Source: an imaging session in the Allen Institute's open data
# Three neurons track a resting rhythm in visual cortex, and one direction of motion switches it off

Among 626 neurons recorded in four visual areas of one mouse, the three most active followed the state of the brain far more than the scene on the screen. They sat in two different areas, yet they rose and fell almost as one cell. What they tracked was a rhythm of about four cycles per second that came and went across the visual cortex while the animal sat still.

One stimulus reliably broke this state. When a field of dots drifted leftward, the eye followed, the body often twitched, the rhythm collapsed and the three cells fell quiet. The same dots drifting rightward or upward did far less. Meanwhile a separate, sparse set of neurons reported the direction of motion about equally well with or without the rhythm.

## The circuit and the experiment

Primary visual cortex (V1) feeds a ring of higher visual areas. Three of them, the anterolateral (AL), anteromedial (AM) and posteromedial (PM) areas, are known to respond especially well to coherent motion (Sit and Goard, 2020, Nature Communications). All of them also exchange signals with the thalamus, whose mode of firing changes with arousal. A visual neuron's activity therefore reflects both the scene and the state of the animal.

In this Allen Institute OpenScope session, a male mouse of nearly six months carried the calcium indicator GCaMP6f in its excitatory neurons. Each area was imaged about 9.5 times a second for 63 minutes, in an upper plane (141–174 µm deep) and a lower one (259–270 µm), roughly spanning layer 2/3. There were 171 cells in V1, 219 in AL, 137 in AM and 99 in PM. The recording also captured the neuropil, the mesh of axons and dendrites between cell bodies, whose glow pools the activity of many neurons.

The mouse watched 1,989 one-second displays of moving dots, half a second apart. A wide field of dots moved leftward, rightward or upward, and a small patch moved leftward or rightward. Each appeared alone, or the patch covered part of the field and moved against or across it, never with it. The first block varied coherence, the share of dots moving together. Three later blocks used full coherence and varied density, speed and patch size. Twelve minutes of sparse visual noise ended the session. With the usual screen placement, leftward means towards the nose, although the session's records do not confirm this.

The mouse ran for only 6% of the time that dots were shown, and sat from about the 11th minute to the 57th. This is mostly a portrait of cortex at rest.

## Three cells in two areas act as one

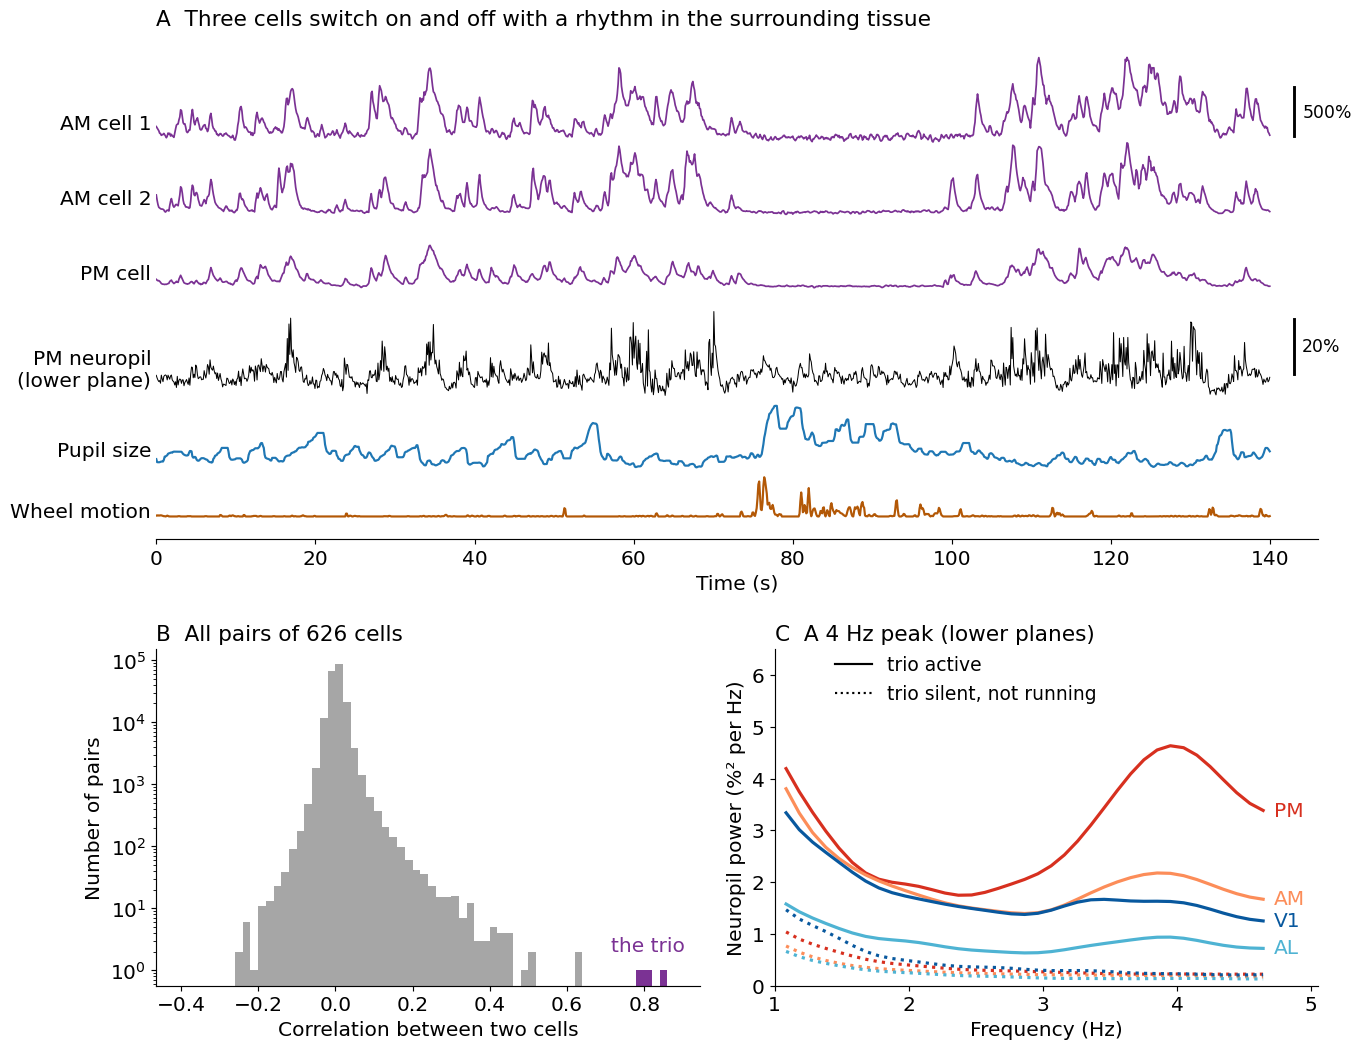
Once the shared glow of the neuropil was discounted, most neurons here were nearly independent. Across 195,625 pairs, the median correlation was 0.003. Two cells in upper AM, 131 µm apart, and one in upper PM had correlations of 0.80 to 0.84 with each other. No other pair exceeded 0.64 (panels A and B).

The stimulus did not bind this trio together, although dot onset gave them a small lift. Their correlations were unchanged when each cell's average response to each display was removed, and they stayed at 0.80 to 0.85 under sparse noise. Nor were they one cell seen three times, or a reflection of the surrounding glow. They were separate cell bodies, and their raw fluorescence rose four- to fivefold, far more than the neuropil's.

The trio was active, meaning that its fluorescence was at least double the resting level, for 33% of the time that dots were shown, and about as often in the brief blank pauses between blocks. Bouts lasted a median of about 1.6 seconds and up to 22 seconds. During running the trio was active only 0.1% of the time. Stillness alone was not enough, however. The pupil was 20% narrower during bouts than when the mouse was sitting and the trio was silent, and 18% narrower after allowing for screen brightness. These cells therefore seem to mark the less aroused part of rest.

## The trio follows a 4 Hz rhythm

When the trio was active, the neuropil flickered. Its power between 3 and 4.7 Hz rose 4- to 14-fold, depending on the plane, while slower fluctuations grew 2- to 6-fold. The spectrum peaked near 3.9 Hz in the lower planes of PM, AM and AL, while V1 showed only a shoulder (panel C). The rhythm was strongest in lower PM. Its frequency is near the limit of the imaging, but the areas were sampled at staggered moments, and their timing fits a true 3.9 Hz cycle running almost in step across all four.

The trio's activity tracked the rhythm's amplitude in lower PM, a plane containing none of the three, with a correlation of 0.76. Records shifted in time never exceeded 0.12. The cells trailed by about 0.4 seconds, as expected if calcium builds up over successive cycles. Individually they scored 0.68 to 0.73. The next best neuron scored 0.40, and the median neuron 0.01. Brain movement is an unlikely source, because the neuropil brightened in unison across each lower plane and the flicker was weakest during running.

Other work describes a 3–5 Hz rhythm in mouse visual cortex that is tied to the visual thalamus and likened to human alpha waves (Nestvogel and McCormick, 2022, Neuron). The rhythm here is probably the same one, although the thalamus was not recorded. What this session adds is how unevenly it reaches the upper layers: it is present in every plane, yet only about one cell body in 200 follows it strongly.

One guess is that these three belong to a rare type with strong input from a shared thalamic source. Another is that they are abnormally excitable, since they were unusually bright. Their identity cannot be settled from fluorescence.

## Leftward motion interrupts the resting state

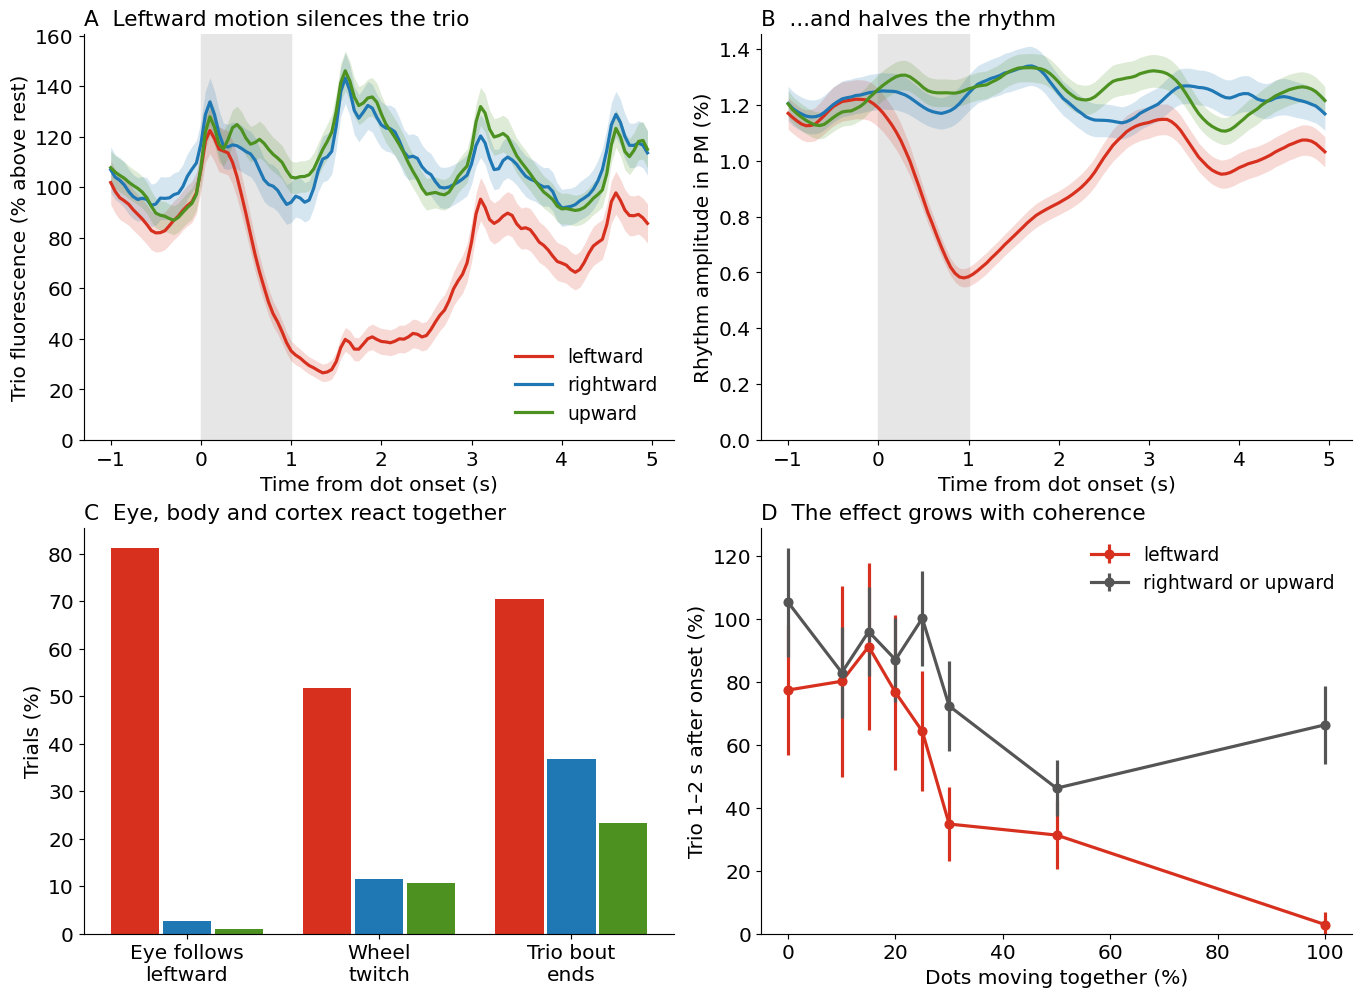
Before a fully coherent field appeared, the trio was equally active whatever direction was coming. One to two seconds after onset, its fluorescence stood 121% above rest on the 637 rightward and upward trials, but only 34% above rest on the 247 leftward trials. None of 5,000 shuffles of the trials produced so large a gap. The rhythm's amplitude halved. An ongoing bout ended on 70% of leftward trials and 28% of the others. Most of the effect had passed three seconds after onset (panels A to C).

The whole animal reacted, in a sequence. The eye began to follow at about 0.1 seconds, shifting leftward on 81% of leftward trials and only 1–3% of the others. It also drifted with rightward and upward dots, but at most half as far. At 0.2 seconds the wheel began to twitch, on 52% of leftward trials that started from stillness against 11% of the others. The trio's slower calcium signal diverged at 0.5 seconds. The pupil, which the light of the dots narrowed by about 6% after the other directions, narrowed little or not at all after leftward motion.

A clear twitch was not needed. On trials without one, the trio still ended at 65% above rest after leftward motion, against 151% after the other directions, although smaller movements could have been missed. Yet when a twitch did follow the other directions, the trio fell too, to 38%. Twitch and collapse are probably two signs of the same brief arousal.

Following with the eye was not enough. At the slowest dot speed the eye travelled almost as far as usual, though more slowly, yet twitches were rare and the rhythm carried on. That comparison rests on 26 trials, but it suggests that following the dots and being roused by them have different speed requirements.

The interruption needed wide, fairly coherent motion, and the small patch moving leftward did not produce it. In the first block, leftward motion lowered the trio's activity from about 30% coherence upward. The other directions did so too, more weakly, and the gap between directions was clear only at full coherence (panel D).

Brainstem neurons that drive the eye's horizontal following reflex are known to prefer motion towards the nose, as do the cortical neurons that project to them (Liu and colleagues, 2023, Nature Communications). A plausible guess is that a pathway with this bias also reaches arousal systems, which then stop the thalamus from oscillating. To a sitting mouse, a world sliding forward may signal that its body is slipping backward. Whatever the route, a comparison between motion directions in this animal is also a comparison between brain states.

## Sharp bursts build up during long stillness

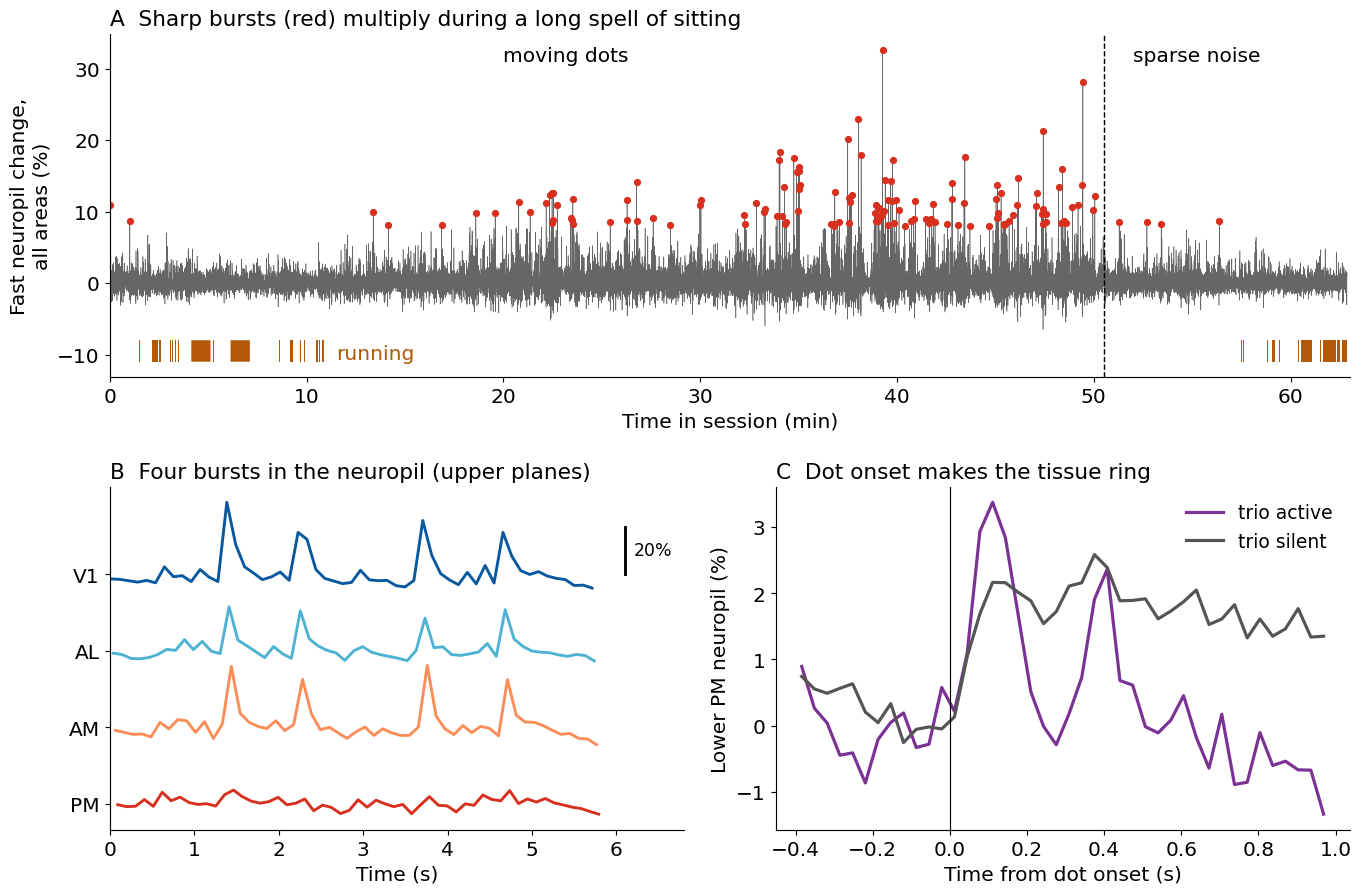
The resting cortex also produced larger, isolated events. On 131 occasions the neuropil, averaged over all four areas, jumped by more than 8%, and once by 33%. It never dropped by that much. A typical burst rose within one frame and lost two-thirds of its height in the next tenth of a second.

Bursts belonged to the trio's state. During the dots, 81% fell in the third of the time when the trio was active, and none occurred during running. Their rate climbed from 0.35 per minute in the first 20 minutes to 4.9 per minute between minutes 30 and 50 (panel A). More time spent in the state explains only part of the climb, because the rate within trio bouts itself rose sevenfold. Under sparse noise the rate fell to 0.3 per minute. The fall came while the mouse was still sitting, so the display probably mattered as well as the stillness.

The bursts had a different geography from the rhythm. They averaged 13–17% in the upper planes of V1, AL and AM, but under 4% in upper PM (panel B) and 9% in lower PM, where the rhythm was strongest. Only about 2% of cell bodies showed a reliable lingering rise beyond the local neuropil, so the bursts probably reflect mainly synchronous activity in axons and dendrites.

Ordinary visual input also met a different cortex in this state. With the trio silent, dot onset raised the lower PM neuropil to a plateau with only a shallow dip. With the trio active, it produced a peak at 0.1 seconds, a return to baseline and a second peak at 0.4 seconds (panel C). Such ringing would be expected from a loop in which excitation recruits inhibition and then rebounds.

The bursts may be an extreme form of normal drowsy synchrony, but they may also be abnormal. Brief epilepsy-like discharges occur in some mice carrying this indicator gene, including one of five of this genotype in a published survey (Steinmetz and colleagues, 2017, eNeuro). Those discharges were usually weak or absent in visual cortex, and the Institute's routine screen for them flagged nothing in this session. Without an electrical recording, both readings remain open.

## A sparse direction code survives the rhythm

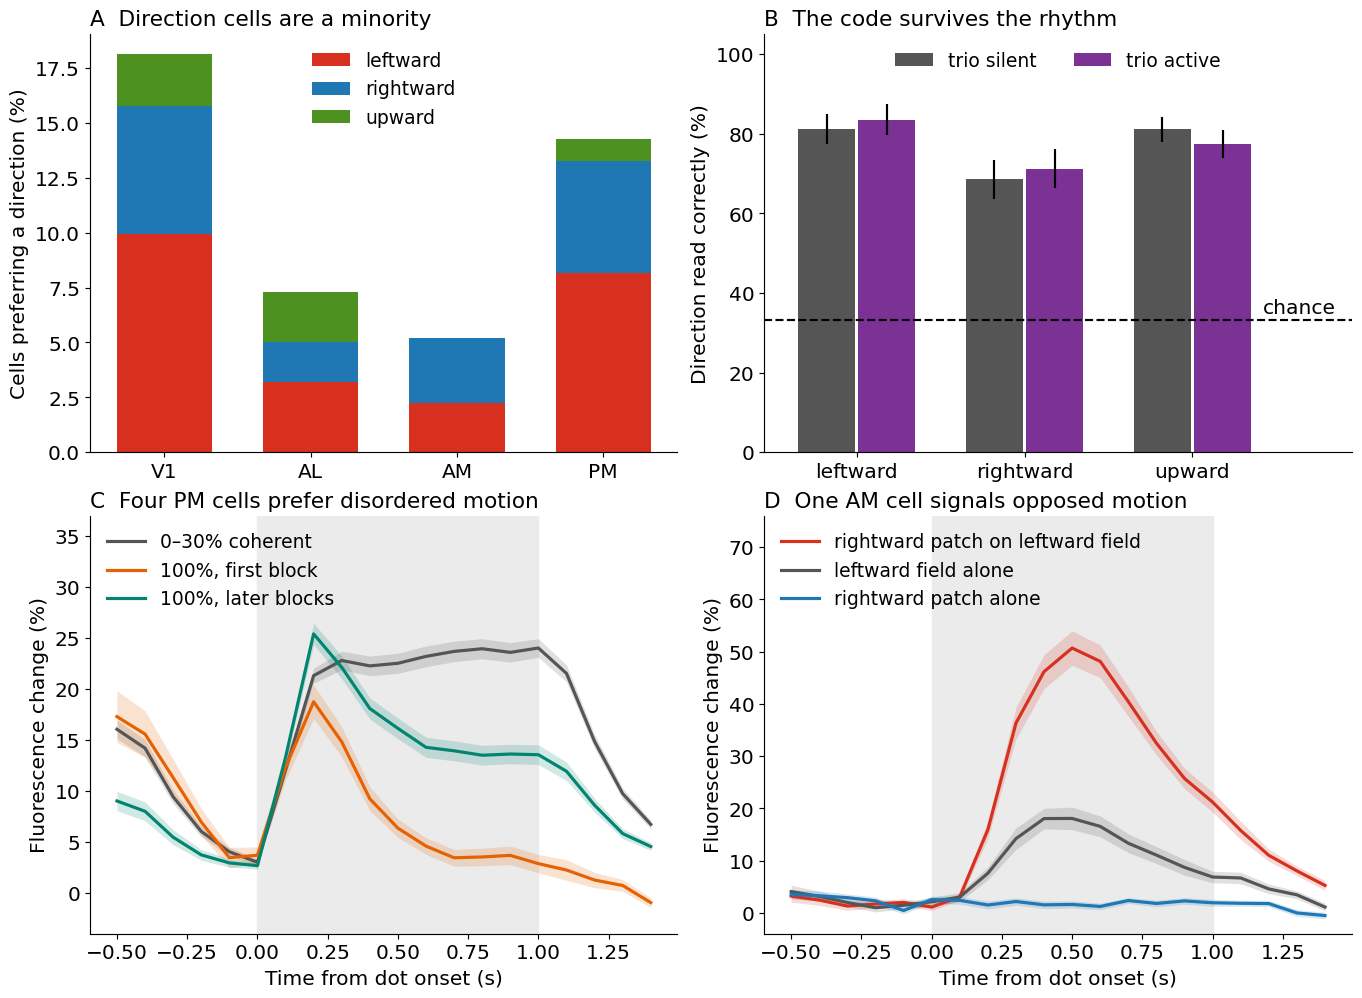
Of the 623 neurons outside the trio, 68 (11%) were excited by the wide field and reliably preferred one direction. They made up 18% of cells in V1, 14% in PM, 7% in AL and 5% in AM (panel A). The total rises to 16% with a more lenient allowance for neuropil. The higher areas therefore did not outdo V1, contrary to what their reputation for motion might suggest, although only three directions and one small region per area were sampled.

Thirty-five cells preferred leftward motion, 23 rightward and 10 upward. The leftward excess deserves caution. After allowing for eye movement, twitches, pupil and the trio's state, the counts were 21, 19 and 9. Some apparent leftward cells may be reporting the animal's reaction. Preferences themselves were stable: of 53 cells that distinguished directions in the first two blocks, 46 kept the same favourite in the last two.

Together the cells identified the direction on 77% of held-out, fully coherent trials, where chance is 33%. In the first block, accuracy was 92% at full coherence, 66% at half and 46% at a quarter, and it was near chance at 15% and below.

Surprisingly, the resting state cost nothing measurable. Accuracy was 77% on 324 trials that began with the trio active, and 77% on 350 trials that began with it silent and the mouse not running (panel B). The match also held for rightward and upward trials on which the trio was active during the display itself. The rhythm is reported to reduce responsiveness (Einstein and colleagues, 2017, Journal of Neuroscience), and single cells' direction signals here were up to a quarter smaller during it, but that difference was not reliable. The code probably survives because it depends on which cells respond over a whole second, whereas the rhythm is brief in each cycle and widely shared. Whether the mouse perceived the motion equally well is unknown.

## Four PM cells prefer disordered motion

In the first block, 16 neurons responded less to fully coherent dots than to disordered ones, and 23 did the reverse. Among the clearest of the first kind were four cells in upper PM, 130 to 276 µm apart. They stayed active throughout wide fields of 0–50% coherence. At full coherence they began to respond and then shut down within about half a second, reaching only 31% of their usual response (panel C above).

They formed a second small ensemble, separate from the trio. Their trial-to-trial fluctuations correlated at 0.17 to 0.49, whereas 99% of pairs in that plane fell below 0.09.

Their response to coherent dots was not fixed. In the later blocks, where every display was coherent, nominally identical dots drove them to 65–80% of their earlier response to disorder, which was not shown again. The change held at matched pupil size. Even the preceding display mattered: in those blocks they responded about half as much after the patch alone as after a wide field. Cells that favoured full coherence changed across blocks in the opposite way, with fluorescence responses falling from 11–13% in the first block to 2–6% later.

One guess is that coherence-preferring cells recruit inhibition onto the four, and adapt once coherent motion becomes common. The delayed shutdown fits this idea, but the two groups did not vary inversely from trial to trial. The blocks also came in a fixed order, so elapsed time or an unrecorded difference in the displays could be responsible.

## The background dominates the patch, with a few exceptions

About 40 neurons, half of them in V1, responded to the small patch alone. Adding the wide field abolished the typical cell's response, as judged on separate trials. This resembles surround suppression, in which widespread stimulation recruits local inhibition. No neuron reliably distinguished the two directions of the patch alone, whereas 32 distinguished the same two directions of the wide field with fewer trials.

Two neurons clearly preferred patch and field moving against each other. One in AM brightened by an average of 32% when a rightward patch sat on a leftward field, by 11% for that field alone, and not at all for the patch alone (panel D above). One in AL gave 18% for the combination and essentially nothing for either part. A third cell, in AM, showed a much weaker version for the mirror-image arrangement, with 5% for the combination and almost nothing for the field alone.

Neurons boosted by opposing motion are known in the mouse superior colliculus (Barchini and colleagues, 2018, eLife), and these cells may likewise pick out an object moving against its background. There are simpler possibilities. The patch never moved with the field, so any break in their preferred field might have driven them. Leftward fields are also the ones the eye follows most, which would make a rightward patch move faster across the retina. Receptive fields could not be mapped here, so the patch may have missed many cells that would have responded to it.

## What this cortex was doing

In this one mouse, the same tissue carried two largely separate signals. A stable minority of neurons described the motion on the screen. A widespread rhythm, visible in the neuropil and in three exceptional cells, described how deeply the animal had settled. The rhythm did little harm to the motion signal, but one kind of motion could stop the rhythm within a second. Whether such rhythm-following cells are a normal part of AM and PM, or a peculiarity of this animal, needs other mice to decide.

